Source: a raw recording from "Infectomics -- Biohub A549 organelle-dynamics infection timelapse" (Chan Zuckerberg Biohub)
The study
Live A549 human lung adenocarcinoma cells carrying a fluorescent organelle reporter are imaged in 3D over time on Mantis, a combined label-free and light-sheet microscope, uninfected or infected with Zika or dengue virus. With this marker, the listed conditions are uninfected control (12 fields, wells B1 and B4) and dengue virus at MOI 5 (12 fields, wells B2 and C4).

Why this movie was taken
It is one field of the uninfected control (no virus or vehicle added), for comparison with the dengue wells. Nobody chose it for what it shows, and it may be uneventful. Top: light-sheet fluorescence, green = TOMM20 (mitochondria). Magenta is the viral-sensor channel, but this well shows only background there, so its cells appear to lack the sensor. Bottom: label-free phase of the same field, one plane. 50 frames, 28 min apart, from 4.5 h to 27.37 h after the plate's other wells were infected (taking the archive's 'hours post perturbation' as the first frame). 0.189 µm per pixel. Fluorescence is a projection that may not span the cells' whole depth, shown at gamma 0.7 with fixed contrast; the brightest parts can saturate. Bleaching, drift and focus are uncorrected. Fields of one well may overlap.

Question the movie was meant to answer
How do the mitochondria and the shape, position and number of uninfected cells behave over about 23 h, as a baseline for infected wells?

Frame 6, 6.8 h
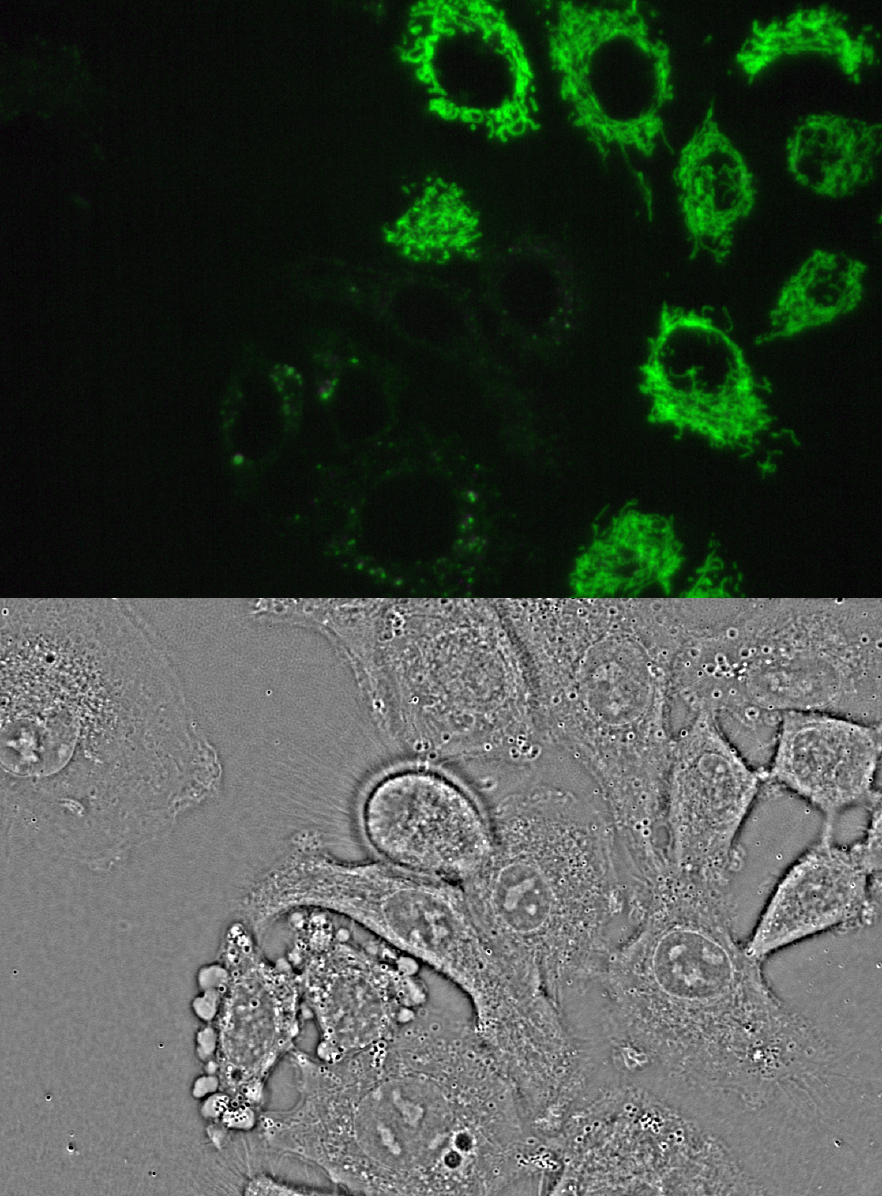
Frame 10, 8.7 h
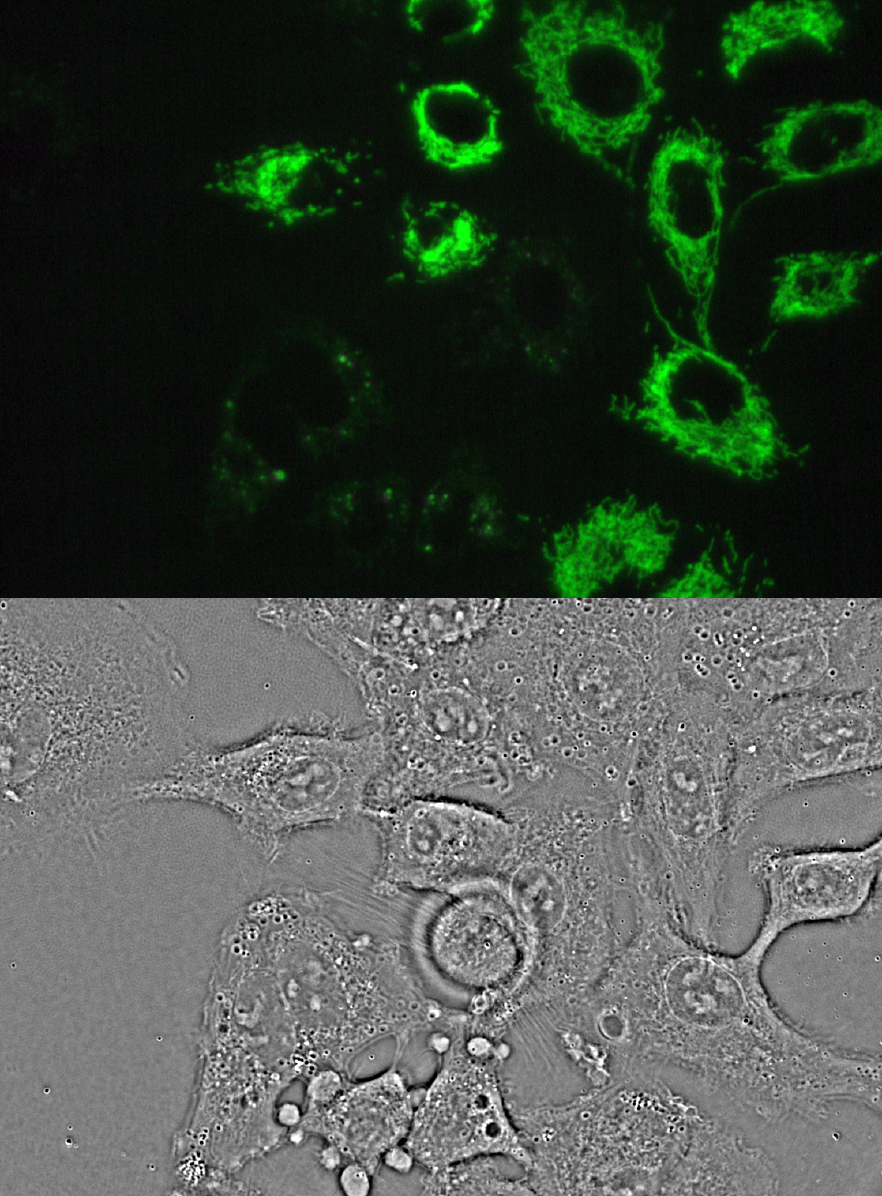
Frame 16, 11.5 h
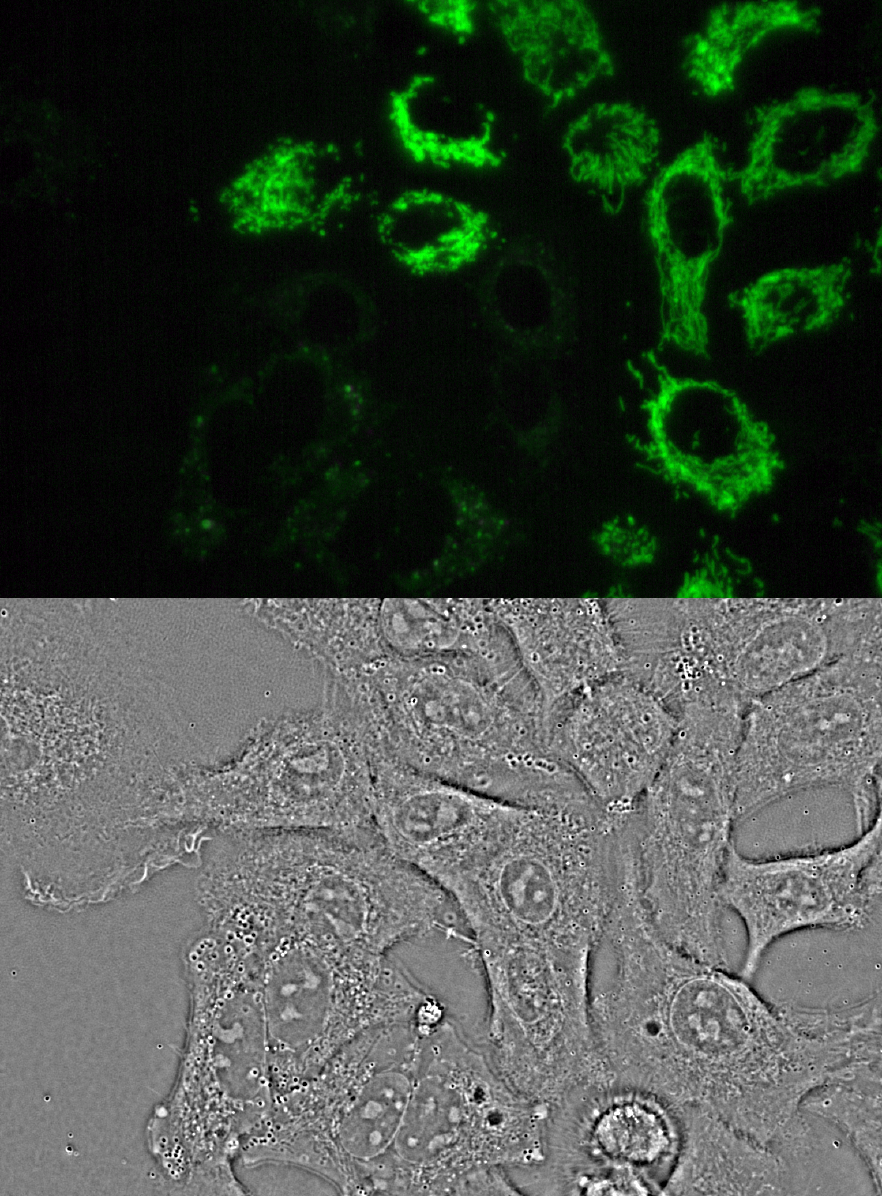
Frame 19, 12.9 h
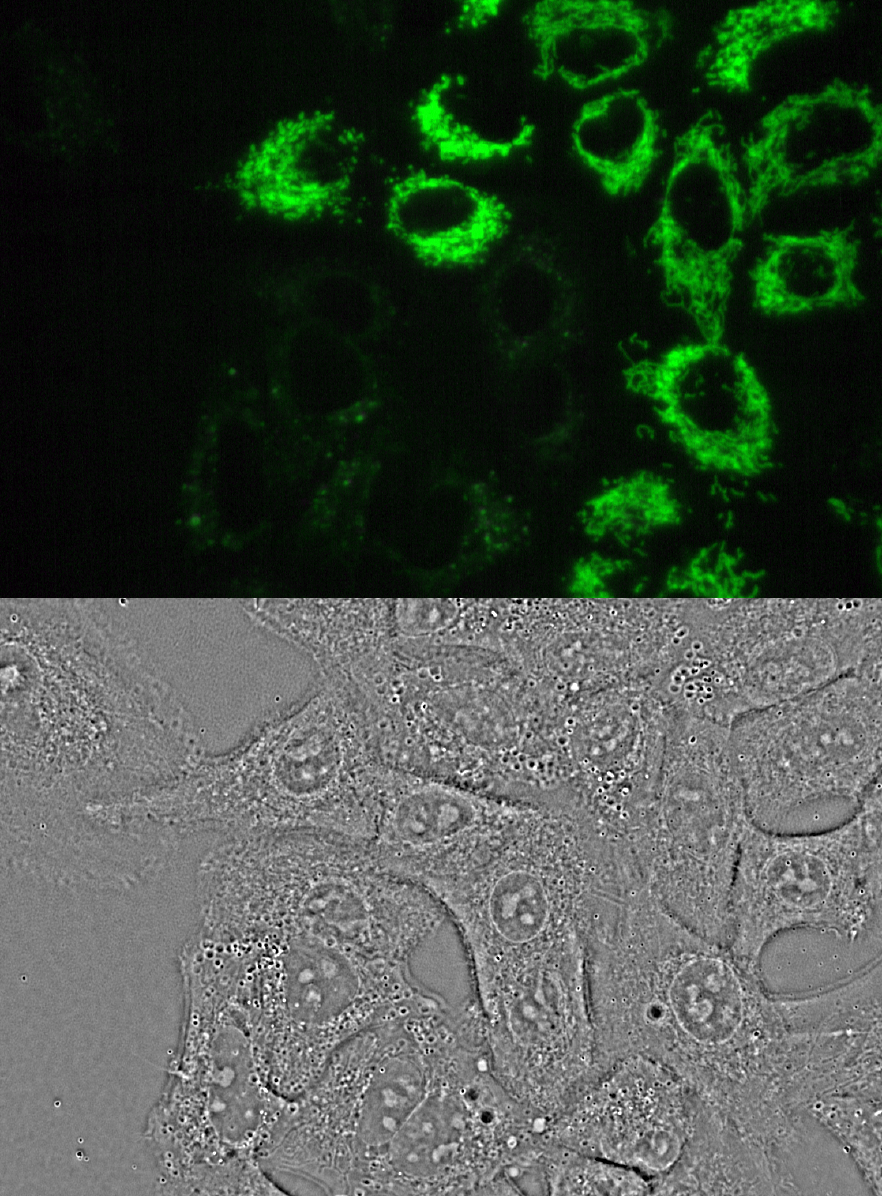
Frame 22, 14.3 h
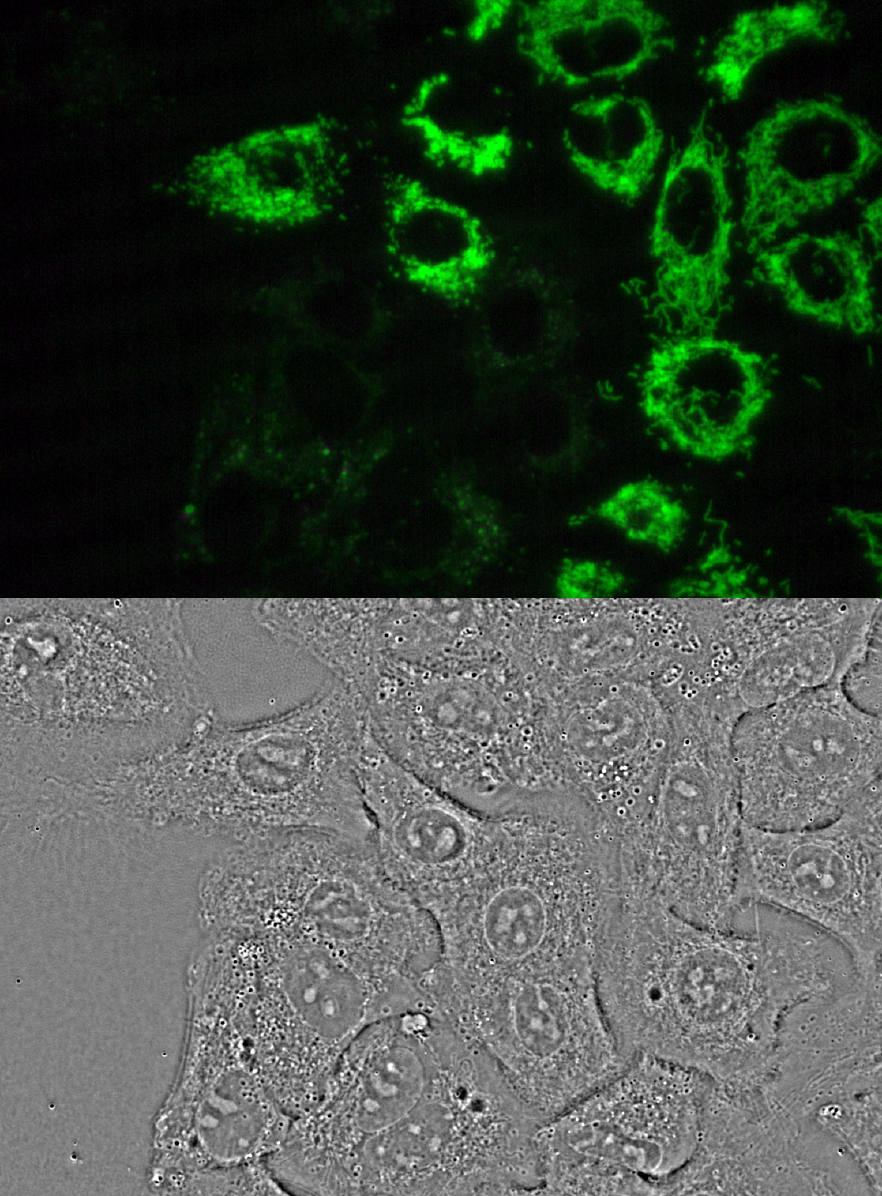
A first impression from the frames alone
The two divisions with violent blebbing are the two with abnormal outcomes. Seen: both large, granule-rich unlabelled mothers produce daughters covered in big blebs. TOMM20-positive cells and the arched unlabelled cell divide with much smoother surfaces. The first pair flattens, then both sisters die at 21.3-21.8 h. The second pair flattens but keeps two nuclei pressed together. Known: excess or misplaced cortical contractility can destabilise cytokinesis, and failed or faulty division can lead to binucleation or delayed death. Inference: strong blebbing at division may be an early mark of a compromised, perhaps polyploid or aged, subpopulation whose defect appears many hours later. The notes treat the blebbing, deaths and joined nuclei as separate events. There are only two such divisions, so coincidence is quite possible.

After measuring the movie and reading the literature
Blebbing at division: one later death, link unproven
Two neighbouring grainy cells divided with large membrane bubbles, but only one of the two pairs of daughters clearly went wrong (both died about 15 hours later), and too few strongly bubbling divisions could be followed long enough to say whether the bubbling predicts anything.

What is missing comes first: no strongly blebbing division in the other control fields could be followed for the 15 h needed to test the claim, and no membrane or DNA marker shows whether the second pair is binucleate. The proposed link is therefore unsupported, not refuted.

Two neighbouring, granule-rich cells in an uninfected field do divide with conspicuous blebs: one between frames 5 and 6, the other between 9 and 10. A crude count of compact bright objects rises from zero to 488 px at frame 6 and to 564-835 px at frames 10-11, then returns to zero within about three frames. They are 2 of 13 divisions counted by eye. Both daughters of the first collapse at frames 37 and 38, about 14.5 and 14.9 h after division. No other corpse was noticed, so death followed 1 of 2 blebbing and 0 of 11 smooth divisions. That contrast favours the first reader, though it rests on one lineage and follow-up of the smooth divisions is uneven.

The second pair is not shown to be abnormal. Two bodies with a gap are plain at frame 10. Later the nuclei abut across a seam measured at 14-16 µm, while granules ring both. Two apposed sisters or one binucleate cell would both fit in a single phase plane. The TOMM20 distinction is also softer than stated: the cells are dim, not empty, and an equally dim neighbour divides smoothly.

Across five control movies I found 4 divisions with bleb area of at least 300 px: one pair died, one is undecided, and two flattened and were alive at the end of recording, but after only 1.9 and 5.6 h. One moderate case, 147 px, had both daughters apparently alive after 17.7 h. So blebbing cells can recover their shape, and moderate blebbing is compatible with survival; large blebbing with long follow-up was seen only in the main movie.

Polar blebs are known in normal anaphase and increase when cortical actin is weakened (PMC8065111). Cortical-linker knockouts couple blebbing to multinucleation (PMC6933522), and sister death times correlate under drug (PMC6303304). I favour ordinary variable blebbing plus one lineage that later died (about 60%, inference). A shared stressed state is the main rival (about 28%): one doomed sister blebbed again at frames 27-32. Failed cytokinesis from excess contractility is unlikely for the dying pair, which had separated, and is untested for the other. The record reports none of this.

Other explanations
1. Shared cell state (about 28%, inference): dim, granular, perhaps stressed cells bleb more and are more likely to die. For: both mothers granular and adjacent; left sister re-blebs at frames 27-32; both sisters die within one frame interval, as sister death times correlate in drug-treated leukaemia cells. Against: a granular blebbing cell in B1_002000 was alive for over 10 h; the arched cell is equally dim yet smooth; only one lineage died.
2. Excess cortical contractility damages cytokinesis, giving binucleation and delayed death (first reader; about 7%). For: cortical-linker knockouts bleb abnormally and become multinucleate; granules ring both pair-2 nuclei. Against: both mothers made two visible bodies; the dying sisters were two separate cells; binucleation of pair 2 is undecided. No myosin or DNA reporter, so untested.
3. Damaged or aneuploid mother, with bleb size incidental (about 5%): fits concordant sister death; untested.
4. Sampling: at 28 min, some 'smooth' divisions may have blebbed between frames. This could exaggerate the contrast and may act with any of the above; it cannot explain pair 1, which shows blebs in three frames.

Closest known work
Nearest opened: PMC8065111 (passages): control HeLa cells show small dynamic polar blebs in anaphase; DIAPH1 depletion increases blebbing, and the polar actin change is tied to completing division. Same: division-time blebs in phase time-lapse. Differs: HeLa, knockdown; the passages read do not link bleb size to daughter death.
PMC6933522 (passages): CLIC4/CLIC1 knockouts show abnormal polar blebbing and furrow regression; multinucleation 3.0% in controls, 10.23% and 7.43% in CLIC4 knockouts. Same: blebbing with failed division. Differs: genetic perturbation.
PMC3142233 (passages): drug-induced cytokinesis failure in HeLa, apoptosis about 7 h later. Differs: death of binucleate cells; here the dying sisters had separated.
PMC6303304 (passages): sister times to death strongly correlated under vincristine. Differs: drug-treated leukaemia cells.
PMC9101266 (search abstract only): dormant polyploid A549/H1299 cells. Differs: irradiated; no bleb data in the abstract.
Left as new: only the untested idea that spontaneous large blebs forecast death of both sisters in unperturbed A549 cells, resting on one pair.

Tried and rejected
Laplacian blob count: did not separate blebbing from smooth divisions because it counts cytoplasmic granules; dropped. Compact-object count: finds the visible blebs of pairs 1 and 2 and B4_000000 frame 46, but gives 0 for small blebs seen by eye (B4_000000 frames 7-8; B1_002001 frame 31) and an unexplained 3/237 in B4_001001 frame 21, four frames after a finely blebbing pair; so it only backs up visual scoring. Ridge detector: mostly image-border ridges; did not settle binucleation. Text rendering: unreadable. Zoomed strips of other movies could not be shown after the picture limit, so those cells were judged on the reduced montages of checks. Chance estimate: 1 in 78 if both outcomes were abnormal, 2 in 13 with only pair 1; neither is a fair test, because the pattern was chosen after looking and the cells are neighbours. Search on spontaneous death of both sisters refused by the limit.

